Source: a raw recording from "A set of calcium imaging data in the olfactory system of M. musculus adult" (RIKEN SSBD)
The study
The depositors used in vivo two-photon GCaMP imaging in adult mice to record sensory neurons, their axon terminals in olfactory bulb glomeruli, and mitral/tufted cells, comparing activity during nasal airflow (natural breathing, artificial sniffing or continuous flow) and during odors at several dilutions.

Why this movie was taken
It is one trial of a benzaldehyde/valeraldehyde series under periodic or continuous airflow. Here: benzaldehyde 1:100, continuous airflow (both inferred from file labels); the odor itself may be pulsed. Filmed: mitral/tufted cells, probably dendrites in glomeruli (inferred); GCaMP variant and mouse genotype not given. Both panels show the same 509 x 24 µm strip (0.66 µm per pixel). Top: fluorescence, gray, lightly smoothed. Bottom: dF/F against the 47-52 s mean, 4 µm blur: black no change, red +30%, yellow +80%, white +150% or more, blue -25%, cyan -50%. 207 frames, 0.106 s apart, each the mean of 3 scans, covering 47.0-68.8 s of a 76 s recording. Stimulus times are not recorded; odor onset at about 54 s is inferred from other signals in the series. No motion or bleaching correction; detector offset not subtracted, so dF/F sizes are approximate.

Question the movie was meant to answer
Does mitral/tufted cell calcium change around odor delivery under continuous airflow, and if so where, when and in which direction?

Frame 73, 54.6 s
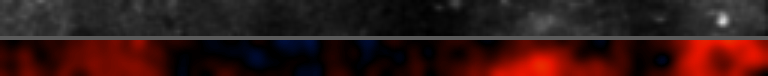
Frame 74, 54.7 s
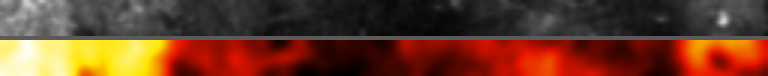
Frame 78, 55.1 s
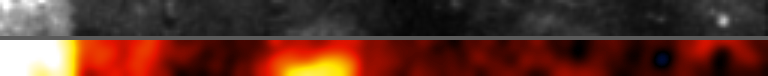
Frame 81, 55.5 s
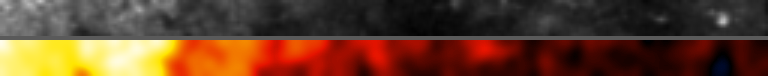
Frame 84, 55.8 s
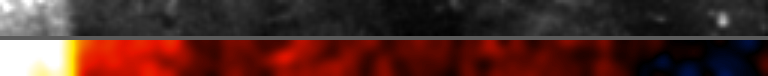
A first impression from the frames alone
The earliest responders fire once, skip later pulses, and one of them falls below rest. Seen: at 54.6 s these two regions rise about 20-30%, before the abrupt rise of the end and adjoining zones at 54.7 s. They fade by about 55.1 s. The area around the compact structure is near or below baseline by 55.8 s and about 3-5% low by 56.4 s, while other zones go on to ten bursts. Known from other work: sensory neurons can respond to airflow pressure as well as odor, and fast feedforward inhibition can shorten output-cell responses. Inference: this could be a high-affinity input that is quickly inhibited, or a response to a pressure transient when the valve opens rather than to benzaldehyde. A valve transient would explain both the lead and the lack of repetition.

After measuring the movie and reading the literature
Two early smell-map regions are damped by benzaldehyde
In an unspecified mouse's smell centre, two regions light up first when benzaldehyde pulses begin; one then falls below its resting level in all three benzaldehyde recordings, yet both answer every pulse of a second odor in a comparable recording.

The tests that would settle the cause could not be run: there are no blank pulses, dilutions, flow records or sensory-axon recordings here. What follows is what was seen, in what is probably one field of one animal.

The early rise is real. In 2 of 2 continuous-flow benzaldehyde trials, the neuropil round the compact structure (halo) and the diffuse patch lead the adjoining zone, by an interpolated 60-80 ms. At frame 73 they stand 23-25 baseline SD up.

The rest of the observation holds for the halo and not for the patch. The halo has one large event, returns to rest near 55.9 s, and sits 6-9% below it on the display scale. It is below rest during odor in 3 of 3 benzaldehyde trials. Drift correction changes none of this. The patch ripples on at the pulse rate and stays above rest in both continuous trials. Whether the ripple is local is open: a dark gap ripples as much, yet subtracting it leaves most of the patch ripple.

The other movies argue against a valve that clicks once. With continuous valeraldehyde both regions answer 10 of 10 pulses. In the one periodic benzaldehyde trial both regions follow clean air before odor, lose over 90% of that rhythm, and have not recovered 8 s after the train. So failure to repeat depends on the odor. The contrast is one of degree: periodic valeraldehyde also lowers the halo mean, by 7% during odor and 22% just after, before it recovers, and it trims the patch rhythm. The adjoining zone also dips after benzaldehyde.

What drives the first rise is not known. Its map is alike for both odors, even with all responsive regions left out (r 0.71-0.80), and resembles the clean-air map. That fits a shared flow component. Yet shared chemical sensitivity predicts the same, and brightness explains part of the match. The lead recurs through the continuous valeraldehyde train but nearly vanishes in the periodic one, so it is not a fixed property of these regions.

The reader's 'quickly inhibited' idea fits the outcome; the mechanism is untested, since mitral/tufted signals cannot separate bulb inhibition from sensory-neuron inhibition. The nearest work opened describes brief excitability, then prolonged odor-evoked inhibition, with benzaldehyde among the odors (PMC12236928). What remains new is small: suppression of an airflow-following early region across a pulse train. The probable source paper could not be opened and may plot this.

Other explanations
R1. Valve or pressure transient.
As full account of lead and non-repetition: 0.05. Against: 93 answers 10 of 10 pulses, and 90 loses an existing clean-air rhythm.
As contributor to the first rise: 0.45, untested without blanks. For: frame-73 maps for the two odors match (r 0.90 and 0.95; frame 74 r 0.17 and 0.12), and still match without adj and end (0.97, 0.98) or without adj, end, patch and halo (0.71, 0.80); r about 0.7 with the clean-air map. Against: maps also correlate with plain brightness (0.66-0.72 with adj and end left out), neighbouring blocks are not independent, and shared chemical sensitivity predicts the same.

R2. High-affinity benzaldehyde input quickly inhibited, about 0.25. For: early rise, fast collapse. Against: same early regions with valeraldehyde; little added response in 90. No dilution series.

R3. Receptor-level inhibition of sensory neurons, 0.35. For: suppression in 90 outlasts odor by about 8 s. Untested.

R4. Drift, focus, bleaching, 0.05 for the main effect. Against: drift-corrected values unchanged in 5 of 5 movies; 93 drifts 1.3 px with no halo drop during odor. Axial drift cannot be measured from one plane and may add to the long tail, since the compact structure also dims in 89, 88 and 90.

R5. Diffuse light as source of the patch ripple, 0.35, lowered: gap subtraction did not remove it, and it added a false rhythm to the halo (0.022 to 0.124), so the gap is a poor background estimate.

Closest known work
NEAREST: PMC12236928 (opened, passages): M/T cells have a brief window of excitability at sniff start, then prolonged odor-evoked inhibition, with benzaldehyde among the suppressing odors. Same: early excitation, then inhibition. Differs: within a sniff, mostly later-activated glomeruli suppressed. Left as new: an early, airflow-following region damped across a pulse train by one odor and not comparably by another; seen in one field.

Others, passages opened:
PMC11908152: M/T glomeruli excited and suppressed by odors including benzaldehyde across concentrations; no pulse-by-pulse airflow comparison in what I read.
PMC8578712: M/T tuft suppression persists after GABA-B block, so largely not presynaptic.
PMC6597857: inhalation-linked suppression; 22 of 231 superficial tufted cells respond to clean air.
PMC12506969: airflow processing in the bulb.
PMC7335155: antagonism in sensory neurons; cites Inagaki et al. 2020, not opened.
PMC3610170: clean-air sniff modulation of M/T signals.

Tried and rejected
- Valve-only account: rejected by 93 (10 of 10 pulses) and 90.
- Lateral drift as cause: rejected by drift correction in 5 of 5 movies.
- 'Patch skips later pulses': rejected as stated.
- Diffuse light as the settled cause of the patch ripple, which I favoured earlier: not supported by gap subtraction.
- Lead unique to the first pulse: in 93 halo and patch lead adj by about 45 deg (about 75 ms) in later pulses. But it is not a fixed property: in 95 during odor the patch lead is 2 deg and the halo lead 11 deg, and in clean air the halo lags adj by 23 deg; in 89 and 88 the later patch ripple lags adj by 75-77 deg.
- First-peak search in a check gave wrong onset times where later pulses were larger; replaced by a check. Fixed windows in a check give false zeros for phase-shifted pulses in end and patch; oscillation amplitude used there.
- Movie averaging, smoothing and excerpting: 3-scan averaging and 0.106 s frames blur a 60-80 ms lead but cannot reverse the order at frame 73; the 4 um blur cannot join regions hundreds of um apart; the excerpt ends at 68.8 s, so recovery afterwards is unknown.

